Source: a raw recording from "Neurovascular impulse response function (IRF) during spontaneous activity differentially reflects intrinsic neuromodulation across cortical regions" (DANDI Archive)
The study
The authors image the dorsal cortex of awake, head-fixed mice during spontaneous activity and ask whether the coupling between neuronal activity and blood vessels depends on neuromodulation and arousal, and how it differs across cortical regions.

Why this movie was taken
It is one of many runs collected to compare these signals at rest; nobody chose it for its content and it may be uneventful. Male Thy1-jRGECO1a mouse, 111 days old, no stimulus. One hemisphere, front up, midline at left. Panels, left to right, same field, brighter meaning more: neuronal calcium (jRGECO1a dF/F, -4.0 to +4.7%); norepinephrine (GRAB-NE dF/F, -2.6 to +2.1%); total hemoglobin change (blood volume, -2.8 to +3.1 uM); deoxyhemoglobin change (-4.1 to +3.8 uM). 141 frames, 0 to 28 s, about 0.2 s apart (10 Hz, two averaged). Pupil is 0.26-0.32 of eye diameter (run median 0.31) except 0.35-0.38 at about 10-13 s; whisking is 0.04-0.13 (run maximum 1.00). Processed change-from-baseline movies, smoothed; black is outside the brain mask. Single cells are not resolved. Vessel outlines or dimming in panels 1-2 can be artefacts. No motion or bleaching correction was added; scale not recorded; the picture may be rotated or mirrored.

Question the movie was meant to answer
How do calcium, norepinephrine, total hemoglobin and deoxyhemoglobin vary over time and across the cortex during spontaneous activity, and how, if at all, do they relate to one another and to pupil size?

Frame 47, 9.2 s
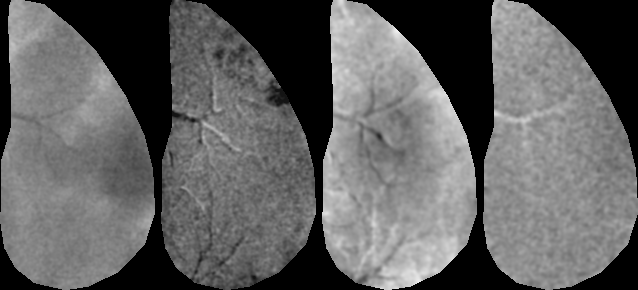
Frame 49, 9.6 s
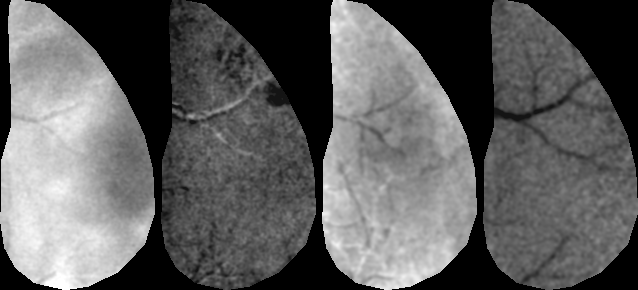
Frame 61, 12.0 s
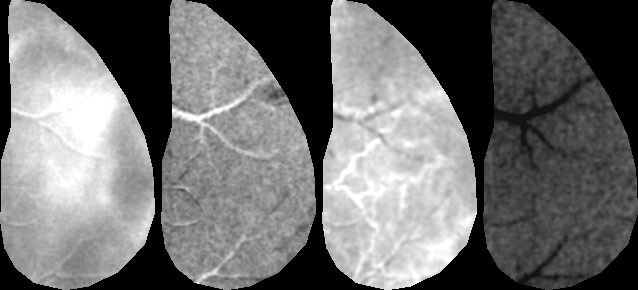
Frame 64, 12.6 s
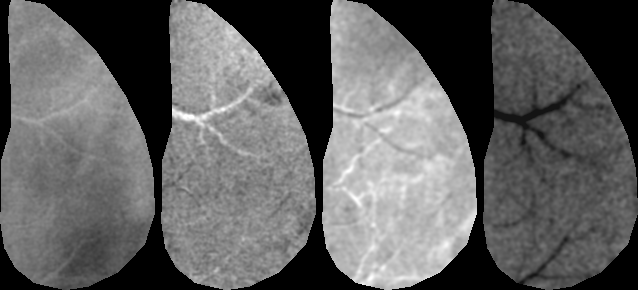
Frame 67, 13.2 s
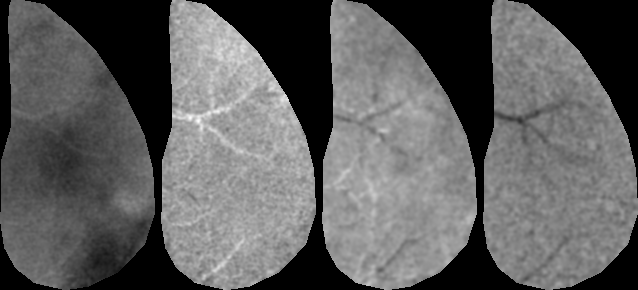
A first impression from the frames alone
The largest calcium crest is followed by no extra medial filling. Frames show the arteriolar tree and medial cortex already very full by 10.8-11.2 s, after the 9.4-9.8 s activity. The hemisphere-wide calcium crest at 11.8-12.0 s is the largest of the run, yet medial blood volume and arteriolar contrast are weaker at 12.6 s than at 11.2 s. With the run's usual delay of about 1 s, a second medial rise would be expected near 12.8 s, and 12.8 s is lower still. Lateral and anterior-lateral cortex hold their filling longer. Inference: medial arterioles may have been near maximal dilation or refractory, the second crest may have been too brief, or arousal (pupil dilated at 10-13 s) may have added a constrictive influence or truncated the response.

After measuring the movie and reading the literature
Sustained brain activity explains the single blood-volume rise
In one resting mouse, a long two-peaked burst of neuronal activity gave one rise and fall in cortical blood volume, and a simple fixed relation between activity and blood accounts for most of the missing second rise, though not for every moment of it.

When cortical neurons fire, nearby arterioles widen and blood volume rises shortly after. The first reader saw the largest calcium crest, at 11.8-12.0 s, apparently bring no extra blood into medial cortex, and suggested exhausted, refractory or constricted arterioles.

In this one event the basic sight is real. Medial total hemoglobin reaches 2.42 uM at 11.2 s, is 2.30 at 12.0 s, and falls to 0.86 at 12.8 s. The framing is weaker. Medial calcium was high throughout 9.4-12.0 s, and its second crest (4.27%) was no larger than the first (4.45%), both clipped by the display. The second crest is largest only outside medial cortex, and lateral blood volume peaks later because lateral calcium does.

What goes against my reading comes first. The kernel that predicts the fall predicts onset too early (2.47 vs 0.13 uM at 10.2 s). Kernels fitted only to the rise overpredict 12.8 s (1.92 vs 0.86), as do slower whole-run kernels. At 12.8 s alone, outside-fitted kernels leave -0.68 to +0.03 uM. A small late deficit is therefore not excluded.

Still, the reader's own refutation test is met for level and fall: a linear kernel fitted outside the burst predicts 2.39, 1.43 and 0.89 uM at 12.0, 12.6 and 12.8 s, against 2.30, 1.69 and 0.86. Averaged over 12.4-13.2 s, 0 of 8 such kernels leave a deficit beyond 0.35 uM (1 of 8 if clipped calcium is raised by 3%). The crest itself should add only 0.19-0.53 uM, comparable with residual noise. Part of the drop is a field-wide one-frame step, and arteriolar contrast persists to 12.4 s.

Elsewhere, 2 of 8 late crests in the five other movies also brought no rise and 6 of 8 did, 4 of 4 in the runs attributed to this mouse; random moments pass the same rule about half the time, so this argues only weakly against refractoriness. A ceiling is very unlikely: in another run this mouse's medial hemoglobin rose 6.8 uM. Arousal constriction remains possible: the pupil was enlarged and the dataset description reports norepinephrine-associated constriction. The norepinephrine panel does not rise, but mirrors blood volume and cannot decide. Mechanism is untested.

The source paper's text was not found. The nearest opened paper found equal dilation to 1 s and 5 s stimulation in awake mice (PMC9780254). I judge this an ordinary response, of low interest.

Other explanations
1) Ceiling, about 3%. Against: this mouse's medial HbT reached +6.8 uM above its median in rec_16124004, more than twice this rise (2.42 from a late-run baseline of -0.43). The flat top of bright arterioles is partly clipping. Baselines are separate for each run.
2) Refractoriness or fatigue, about 10%. For: slower or rise-only kernels leave a late deficit; 2 of 8 late crests elsewhere add nothing. Against: 6 of 8 are followed by a rise, 4 of 4 in this mouse; but chance is about half, so weak.
3) Arousal/norepinephrine constriction, about 15%. For: pupil 0.35-0.38 at about 10-13 s; dataset description reports NE vasoconstriction and kernel failure at high arousal; in rec_16124004 HbT fell from 5.8 to 2.1 uM while calcium stayed near 6-10%. Against: the norepinephrine panel does not rise at 10.8-12.6 s (medial -1.2 to 0%), but it mirrors blood volume so cannot decide. Pupil-matched comparison across runs could not be run.
4) Common-mode hemoglobin noise, contributory: steps into 11.8 s (-0.51) and 12.8 s (-0.80) sharpen the fall. Origin untested. Remaining about 7%: unexplained or noise alone.

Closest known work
Nearest opened paper: PMC9780254 (passages): awake mice, arteriole dilation to 1 s and 5 s whisker stimulation peaks equally, larger only at 30 s. Same: a few more seconds of drive need not add dilation. Differs: evoked, two-photon, astrocyte-focused. Nearest record: dataset 001211 description (no PMC id): same recordings, impulse-response failure at high arousal and NE vasoconstriction; no second-crest case mentioned. PMC5648115 (passages): says hemodynamic responses are not completely linear; no paired-burst test. PMC11177117 (passages): imaging system; hemodynamic artefacts and 3-9% jRGECO1a crosstalk in the 470 nm channel. PMC7758068 (abstract only): arousal state changes HbT and coupling; sleep. Left as new: nothing established; only one unexplained onset/offset lag difference in one event.

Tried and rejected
Two-gamma kernels were unstable on 28 s (posterior fit to 11.4 s r 0.13). Lateral outside-fitted kernel failed (r 0.06), so regional kernel comparison was dropped. A parenchyma mask was empty and replaced by high-pass arteriole contrast. Kernels from this mouse's other runs: rec_16124004 predicts 1.85 at 12.6 s (observed 1.69) but 1.66 at 12.8 s (observed 0.86); rec_16124028 gain too low. Late-crest rise rule does not beat chance clearly. No duplicate frames. Not runnable: unclipped or full-rate data, pupil-matched paired bursts across runs.

